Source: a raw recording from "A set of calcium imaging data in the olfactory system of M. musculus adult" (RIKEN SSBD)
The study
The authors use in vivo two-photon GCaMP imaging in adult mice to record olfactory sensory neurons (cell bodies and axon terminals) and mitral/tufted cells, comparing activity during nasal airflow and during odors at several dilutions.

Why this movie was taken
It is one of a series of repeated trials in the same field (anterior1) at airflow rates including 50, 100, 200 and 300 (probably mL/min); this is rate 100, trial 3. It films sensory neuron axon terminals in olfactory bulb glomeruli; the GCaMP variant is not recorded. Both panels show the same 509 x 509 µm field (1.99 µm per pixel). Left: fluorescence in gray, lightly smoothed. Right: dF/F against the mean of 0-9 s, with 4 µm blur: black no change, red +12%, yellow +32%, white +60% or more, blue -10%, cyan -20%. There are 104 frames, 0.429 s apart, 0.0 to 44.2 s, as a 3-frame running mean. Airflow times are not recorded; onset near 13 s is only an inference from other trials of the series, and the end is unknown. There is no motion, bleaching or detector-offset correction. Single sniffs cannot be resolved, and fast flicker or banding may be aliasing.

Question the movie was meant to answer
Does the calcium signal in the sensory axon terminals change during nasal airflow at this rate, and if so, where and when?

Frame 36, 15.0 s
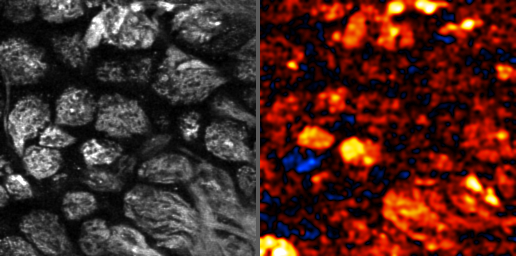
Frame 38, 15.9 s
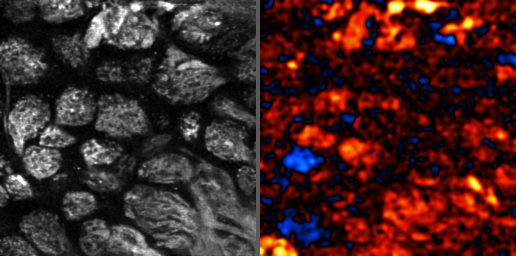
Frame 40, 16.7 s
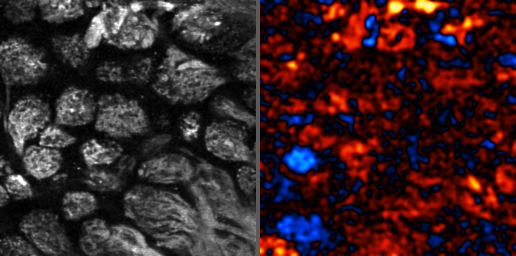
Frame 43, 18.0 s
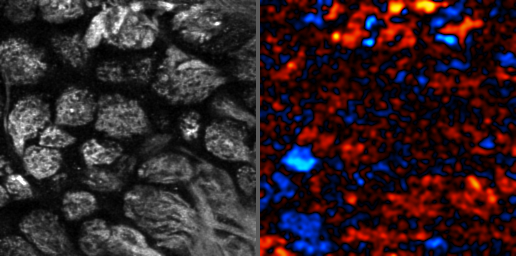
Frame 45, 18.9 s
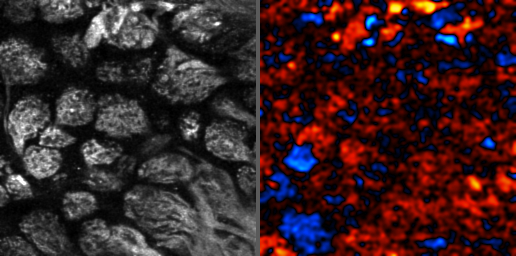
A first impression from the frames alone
Whole-glomerulus suppression with no visible earlier rise, outlasting excitation by many seconds. Frames: this glomerulus is below baseline by 15.0 s while its neighbours are near their peak. It fills its outline by 15.9 s, stays about 10-16% down until about 24-26 s, and keeps a shallow deficit into the 30s. Its excited mid-field neighbours have mostly decayed by 18 s. Knowledge: GABA-B and D2 receptors inhibit olfactory nerve terminals, and sensory neurons also fire spontaneously. Inference: the deficit means either less resting presynaptic calcium through withdrawn spontaneous firing (a receptor channel turned down by airflow or a trace odor), or long interglomerular presynaptic inhibition. Deepening after its neighbours decay slightly favours the first. Suppression that fills one glomerulus coherently during nominally plain airflow is the strongest unexplained feature of the movie.

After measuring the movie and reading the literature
One smell channel dims during airflow
In all six recordings examined of one field in a mouse's smell centre, one bundle of smell-nerve endings dimmed for several seconds or more just after air flow is thought to start, while neighbouring bundles brightened; why it dims is untested.

Terminals of one receptor type converge on each glomerulus, so a whole glomerulus that dims suggests one input channel turned down. The cause is untested: there are no cell-body recordings, drugs, reference channel, filtered-air control or breathing trace.

What is seen is firm. The bright left mid-field glomerulus falls just after its neighbours light up, reaches -17%, and recovers over several seconds. It falls in six of six movies of this field: -11% at nominal rate 50, -15, -15 and -18% at 100, -21% at 200, -28% at 300. Random regions in the low-rate trials never went below -8.7%. Drift is at most 0.25 px where read, and unresponsive glomeruli keep their texture in the five movies read. The dimming stops at the outline while the adjacent glomerulus brightens, which argues against blood absorption without excluding it. The running mean could hide a brief early rise, but not create this fall.

Two parts of the first reading change. The glomerulus is not alone: of 26 regions two fell in all six movies, and a third in five. And the suppression is not shown to be a long after-effect. At rates 200 and 300 neighbour excitation collapses near 23-25 s, suggesting about 10 s of flow; half recovery against unresponsive glomeruli is at 25-27.5 s. At rates 50-100 the neighbours adapt within about 3 s while suppression continues. At rate 50, however, uncorrected recovery comes by about 22 s, so an exact match to flow is not established.

Withdrawal of resting input is favoured because, in the four low-rate movies, suppression holds when in-field excitation has mostly gone, and because from rate 100 to 300 it not quite doubles while neighbour N2's sustained excitation grows more than tenfold. Against it: depth does rise with flow, off-field glomeruli are unseen, this glomerulus showed no excess brightness or spontaneous variance that would mark high resting activity, and its two suppressed companions do not share the grading; one is near zero at rate 300. Lateral presynaptic inhibition therefore remains a serious rival.

The source paper was not available, and the file name suggests its Figure 1D uses this field. The nearest paper opened, PMC7335155, reports inhibitory odour responses in sensory glomeruli. What I did not find in the open papers searched is such a fall during nominally plain airflow. It is a repeatable new case of a known kind, in one field, of unresolved cause.

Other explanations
1) Interglomerular presynaptic inhibition (GABA-B or D2): about 27%. For: T falls 1-2 frames after N2 crosses threshold, deeper at high flow; off-field glomeruli unseen; S2 is excited then falls, and undershoots after flow at rate 300. Against: not proportional to in-field excitation. PMC7335155 cites McGann 2005 for presynaptic inhibition being largely intraglomerular (McGann not opened). The lag is weak evidence: it lies within the 1.3 s running mean, and N2's larger signal crosses threshold sooner.

2) Blood absorption or vessel dilation: about 10%. For: slow course; T, S2 and S3 all lie to the left/lower left. Against: stops at T's outline; N1 brightens; a dim part-ring beside T rises (13-20% in the main movie), although in 100_2 it falls to -3.4% at 22-26 s and its rise may be out-of-focus light. T's contrast falls more than its mean (slope 0.78 against about -15%). No reference channel.

3) Focal shift: about 4%. Against: unresponsive glomeruli keep texture (correlation 0.986-0.994, slope 0.97-1.07) in the five movies read, while T drops to 0.93-0.97 (rate 300 cut off). T's own texture change is also what a purely local axial shift would give.

4) Bleaching, saturation or display scaling: under 2%; the signal recovers and is onset-locked.

5) Changed breathing: included in the peripheral 50%; no record.

6) Anything else, including central modulation: about 7%.

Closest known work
NEAREST OPENED: PMC7335155 (Zak 2020; passages): sensory axon-terminal imaging; says inhibitory responses were more easily detected in glomeruli than in cell bodies. Same: suppressed sensory-terminal glomeruli. Different: odours, freely breathing mice. Left as new: the same kind of fall at the inferred start of nominally plain airflow, in one field.

Inagaki et al. 2020 Cell Reports, "Widespread inhibition, antagonism, and synergy in mouse olfactory sensory neurons in vivo": not opened, known here by title and citation only; possibly nearer.

PMC13116878 (opened, passages): glomerulus-specific basal activity driven partly by sensory-neuron spiking and airflow; mentions odour-inhibited glomeruli. Different: no flow onset.

PMC6597857 (opened, passages): suppression by clean-air inhalation in some tufted and mitral cells. Different: output neurons.

PMC11908152 (opened, passages): odour suppression of mitral/tufted glomeruli, lateral inhibition modelled. Different: output neurons, odours.

PMC12506969 (opened, passages): airflow discrimination and bulb inhibitory networks; no suppressed sensory glomerulus in those passages.

PMC7378796 (opened, passages): sniff-locking of sensory input.

PMC9352350, PMC9354957, PMC10904487: nothing matching in the searched words.

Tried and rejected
Lateral drift: too small where read. Axial shift of the whole field: other glomeruli keep texture in five movies read. Chance region: T far outside. Uniqueness of T: rejected. Brightest glomeruli are the suppressed ones: no significant relation over 26 regions (rho -0.29, p 0.15), which gives no support to a high resting level in T. More spontaneous variance in T before onset: not found (residual SD 1.29%, others 1.07-2.11%), so direct support for strong ongoing activity is lacking; slow sampling makes this weak. Suppression as a long after-effect: not supported. Suppression lasting exactly as long as flow at every rate: not shown (rate 50).

PROCESSING: the 3-frame running mean (about 1.3 s) could hide a brief early rise and blurs the lag, but cannot make a several-second fall confined to one glomerulus. I used the left panel, not the colour map. A single plane is imaged, so no projection is involved; uncorrected offset makes percentages approximate.

Checks crashed part-way and were replaced by 23 and 29. Outputs of 9 and 23 were cut off for the last movies; a check supplies their traces only. Unavailable: checks.

